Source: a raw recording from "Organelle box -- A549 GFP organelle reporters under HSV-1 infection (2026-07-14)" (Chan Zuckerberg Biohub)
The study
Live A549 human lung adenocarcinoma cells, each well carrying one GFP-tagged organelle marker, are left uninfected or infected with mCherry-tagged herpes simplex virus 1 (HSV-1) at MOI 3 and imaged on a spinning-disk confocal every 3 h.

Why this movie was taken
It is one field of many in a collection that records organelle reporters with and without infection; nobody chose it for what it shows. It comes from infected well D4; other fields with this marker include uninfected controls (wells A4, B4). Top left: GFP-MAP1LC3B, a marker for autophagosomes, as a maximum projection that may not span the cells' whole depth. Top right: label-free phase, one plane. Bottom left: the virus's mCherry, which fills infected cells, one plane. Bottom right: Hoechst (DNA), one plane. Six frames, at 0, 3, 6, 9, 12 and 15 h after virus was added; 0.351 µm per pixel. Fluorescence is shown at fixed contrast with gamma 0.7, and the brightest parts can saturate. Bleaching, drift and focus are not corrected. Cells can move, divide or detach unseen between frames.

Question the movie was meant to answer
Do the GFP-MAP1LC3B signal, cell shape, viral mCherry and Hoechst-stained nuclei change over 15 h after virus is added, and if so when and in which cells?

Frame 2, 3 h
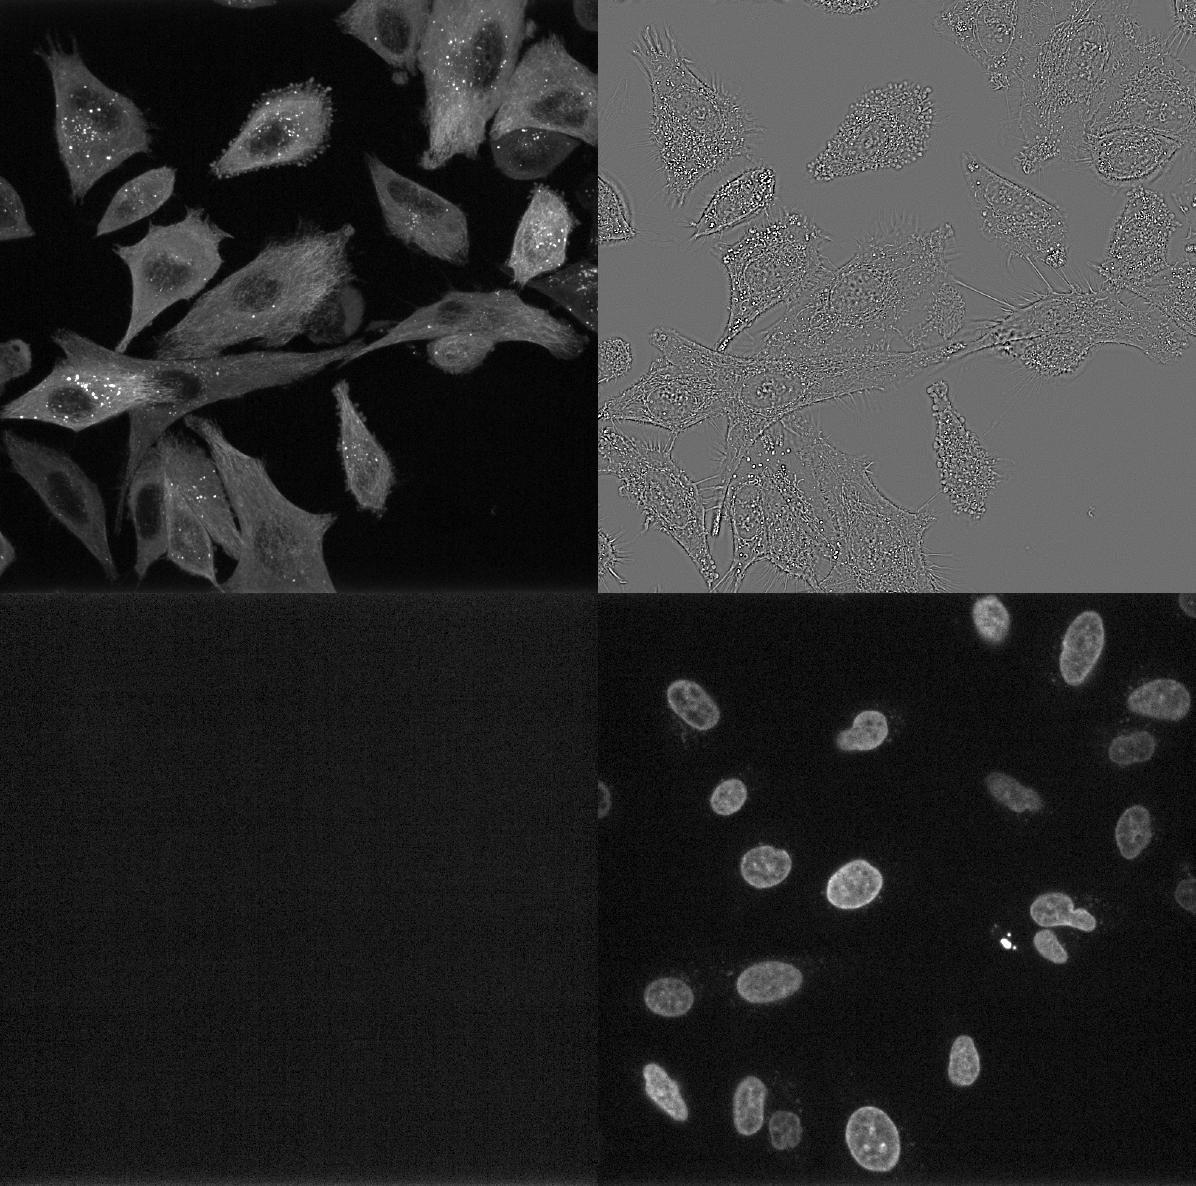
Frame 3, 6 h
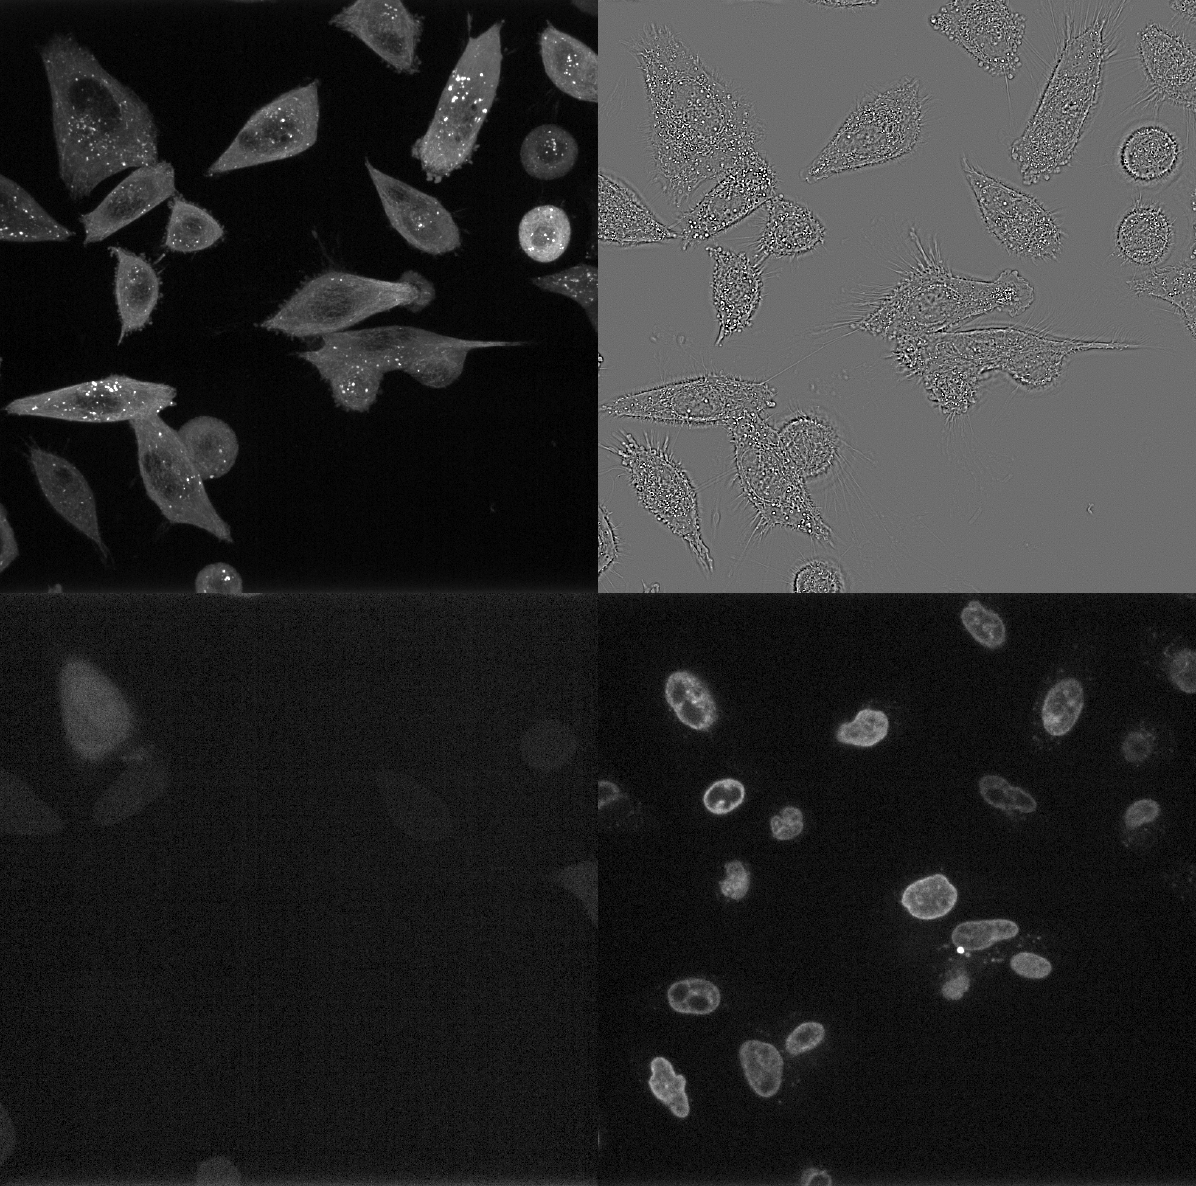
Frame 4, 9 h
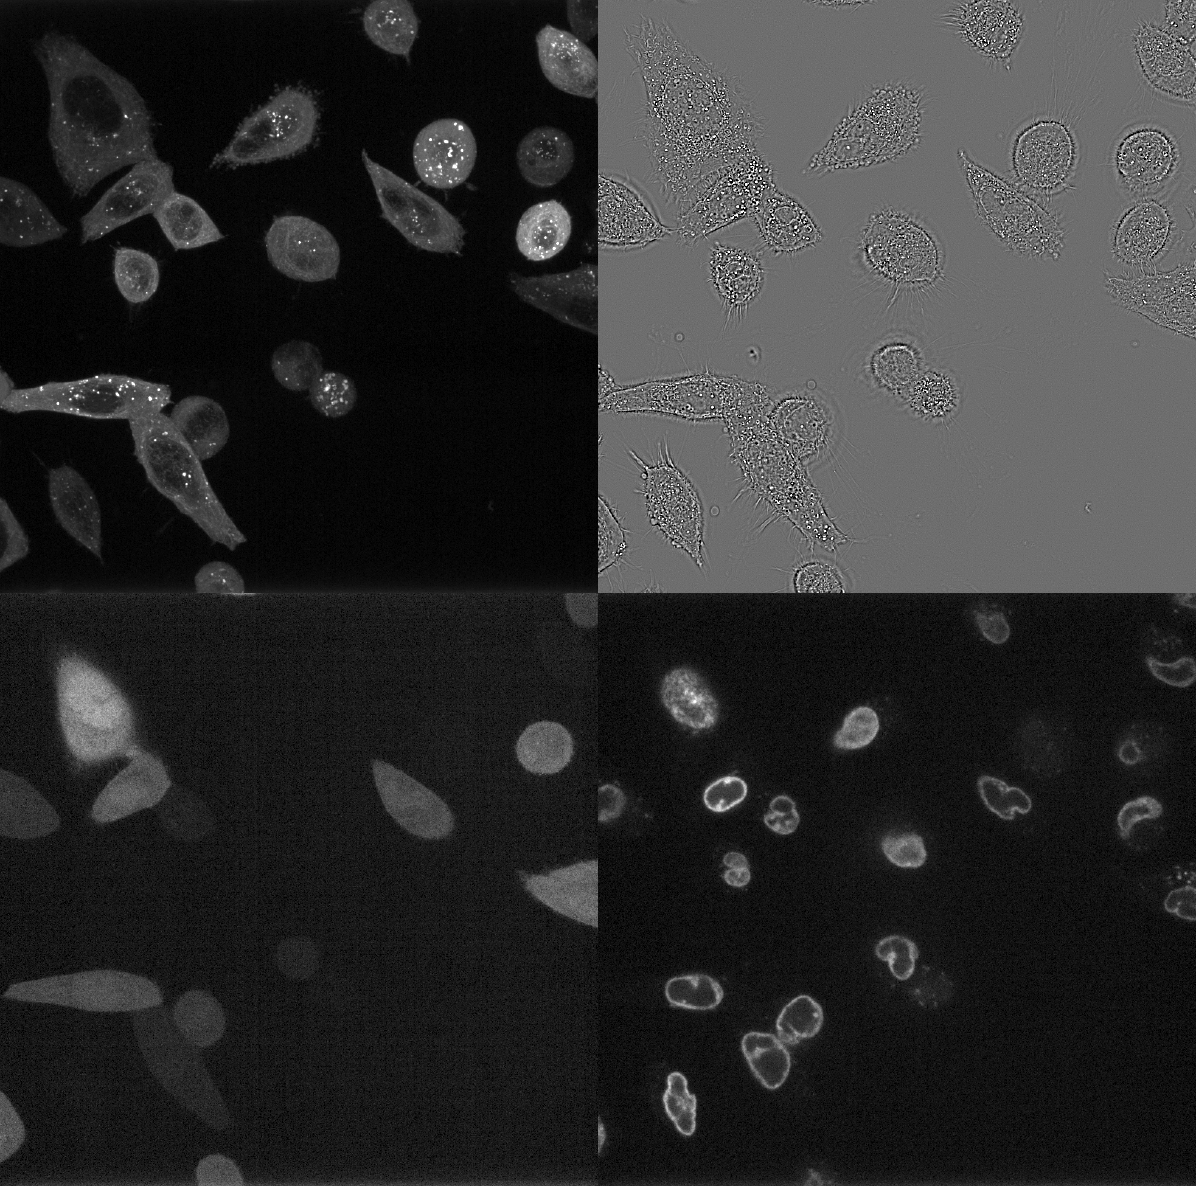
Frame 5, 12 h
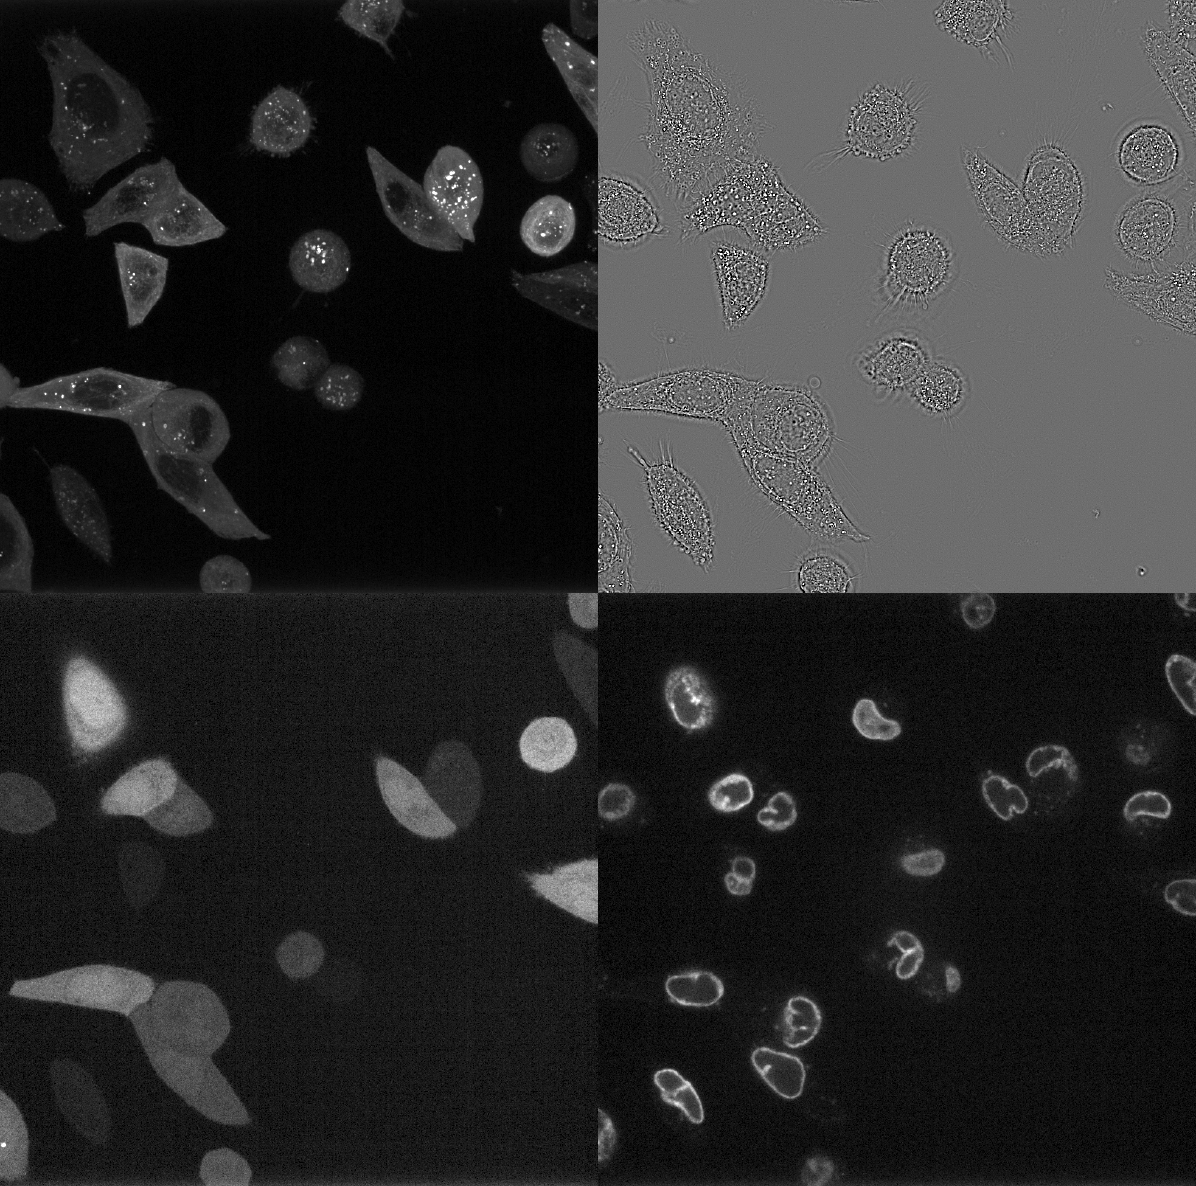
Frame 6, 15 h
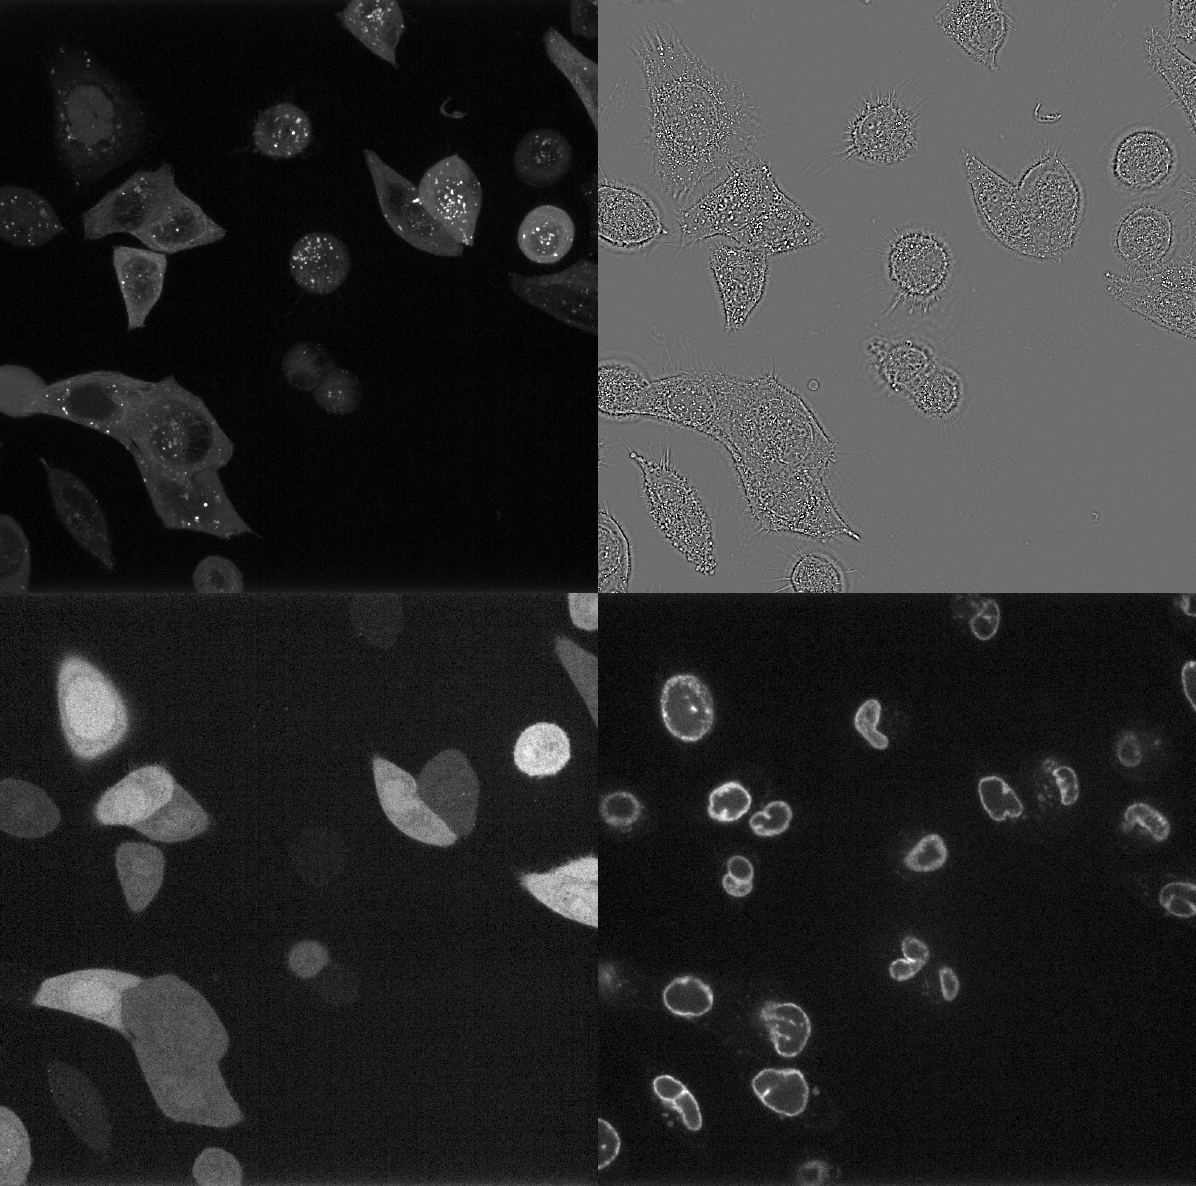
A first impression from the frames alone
Diffuse GFP-MAP1LC3B changes from nuclear-excluded to nuclear-enriched late in infection. Seen: the nucleus is darker than the cytoplasm in GFP at 9 and 12 h, but brighter at 15 h as the cytoplasm dims; the earlier measurement gave about a threefold nuclear rise. Puncta are largely lost, yet mCherry remains. Known: LC3 shuttles between nucleus and cytoplasm and its nuclear pool can be regulated by acetylation. Inference: infection may have altered nuclear transport or retention, or proteolysis may have released a GFP fragment that diffuses into the nucleus. Cytoplasmic loss alone does not explain a nuclear rise, though out-of-focus material above the nucleus in the projection could contribute.

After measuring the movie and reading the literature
Autophagy reporter fills one infected cell's nucleus
In one of 45 virus-positive cell nuclei measured at 15 hours, a fluorescent autophagy protein kept out of the nucleus until at least 12 hours had become concentrated inside it, while the virus's red protein in that cell kept its distribution; the cause is untested.

One cell of 45 measurable virus-positive nuclei at 15 h shows the event, and only in its last frame; 19 of the 20 with the strongest mCherry do not. The tests that would give the cause (z-sections, envelope integrity, free-GFP control, FRAP, blot) could not be run. What follows is therefore an observation about one cell.

In uninfected cells of this line GFP-MAP1LC3B is mainly cytoplasmic and most nuclei are dark; frame medians of the nucleus/cytoplasm ratio lie between 0.12 and 0.48 in two control movies. The target, upper left of D4_8, begins likewise. As mCherry rises and chromatin moves to the nuclear rim, its nucleus enlarges and darkens in GFP, with ratios of 0.28 at 9 h and 0.39 at 12 h. At 15 h it is inverted: even GFP inside the Hoechst rim, dim cytoplasm. Nuclear GFP rises 3.3-fold, cytoplasmic GFP more than halves, and the ratio is about 3.

Viral mCherry in the same pixels keeps a ratio of 1.55, 1.58, 1.53. This argues against membrane leakage and bleed-through, whose ceiling is 14-30 of the 86 nuclear units.

Could the processing have made it? GFP is a maximum projection, so material above or below the nucleus could brighten it, and a changed z-range could dim the cytoplasm. Against this, the bright shape matches the nucleus, is even, thin margins also dim, and most nuclei in the same frames remain dark. Comparing projected GFP with single-plane mCherry is imperfect. I put projection or focus at about 7%; the raw stack would settle it.

Evidence against a broad reading: no repeat in three infected movies; the infected median with mCherry-defined cytoplasm is flat at 0.70, 0.68, 0.69 from 9 to 15 h; summed GFP falls 40%; puncta only halve; and after bleed-through correction the nucleus is no brighter than roughly the former cytoplasm, which weakens retention. A C4_14 cell that lost diffuse GFP kept a dark nucleus.

Mechanism is inference. EGFP-LC3 normally crosses the envelope slowly and HSV-1 dilates pores late, so failure of the barrier or of cytoplasmic anchoring is my first choice (about 35%). A cleaved GFP fragment is close behind (about 28%). Acetylation-controlled transport has no support here.

No paper accompanies the record. The nearest study opened, PMC12294389, reports no nuclear GFP-LC3 at 6 h in infected HOG cells. What remains new is one late reversal, unreported in the openly licensed papers searched: a lead for the other fields and stacks, not a phenotype or a proven effect of infection.

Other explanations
1. Proteolysis frees a GFP fragment that diffuses in (about 28%). For: abrupt even fill with loss of diffuse cytoplasmic GFP. Against: free EGFP is evenly distributed in COS-7 and the freely spread mCherry here is 1.5, versus GFP 2.8-3.0. Not excluded, because GFP is a projection and mCherry one plane.
2. Specific import or nuclear retention of intact LC3, including by acetylation (about 15%). For: the ratio exceeds mCherry's. Against: no molecular evidence, 1 cell. Lost CRM1 export is weak, since blocking it does not move EGFP-LC3 in COS-7 or HeLa.
3. Caspase-trimmed pores (about 8%). In myogenesis trimmed pores lose export and cytoplasmic proteins accumulate in nuclei (PMC10476967). No caspase measure here; the CRM1 result above argues against an export defect alone.
4. Plasma-membrane leakage (about 5%). mCherry is retained and leakage does not raise nuclear GFP.
5. Projection, focus or overlying material (about 7%). See full report; no z-stack available.
6. mCherry bleed-through (about 2%). Ceiling 14-30 of 86 units; nuclear mCherry changed only 4%. Bleaching cannot raise signal.

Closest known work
Nearest, opened: PMC12294389. Same virus, GFP-LC3 reporter. It reports no nuclear GFP-LC3 in infected HOG cells at 6 h and no LC3B in nuclear fractions; nuclear antibody staining was non-specific. This agrees with our target up to 12 h and differs at 15 h, in cell type and in live tracking. What is left as new: one live A549 cell that inverts between 12 and 15 h.
PMC2843706 (opened): EGFP-LC3 is enriched about 1.8-fold in nuclei of uninfected COS-7 cells and exchanges slowly. Nuclear GFP-LC3 itself is therefore old; no virus, no reversal.
PMC6584977 (opened): pore dilation and envelope impairment in HSV-1-infected Vero cells; no LC3.
PMC10476967 (opened): caspase-trimmed pores and nuclear accumulation of cytoplasmic proteins in myogenesis; no HSV-1 or LC3 result in the passages read.
PMC7184752 (abstract only): envelope leakiness in apoptosis.

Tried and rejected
Bleed-through, saturation and bleaching were tested and rejected as the cause of the nuclear rise. A retention argument based on 'nucleus brighter than the former cytoplasm' was weakened after bleed-through correction. The field-wide rise of Hoechst-ring ratios in infected fields (medians 0.30-0.51 at 0 h, 0.77-0.94 at 15 h; control movies 0.12-0.48 throughout) is not counted as this event: rounding, puncta over nuclei and rings including background inflate it. With cytoplasm defined by mCherry, the infected median is flat, 0.70, 0.68, 0.69 at 9, 12, 15 h, so there is no population drift to nuclear enrichment. A C4_14 cell that lost diffuse GFP kept a dark nucleus. GFP conservation is unreliable in a projection. A first survey script failed on an empty set and was corrected.

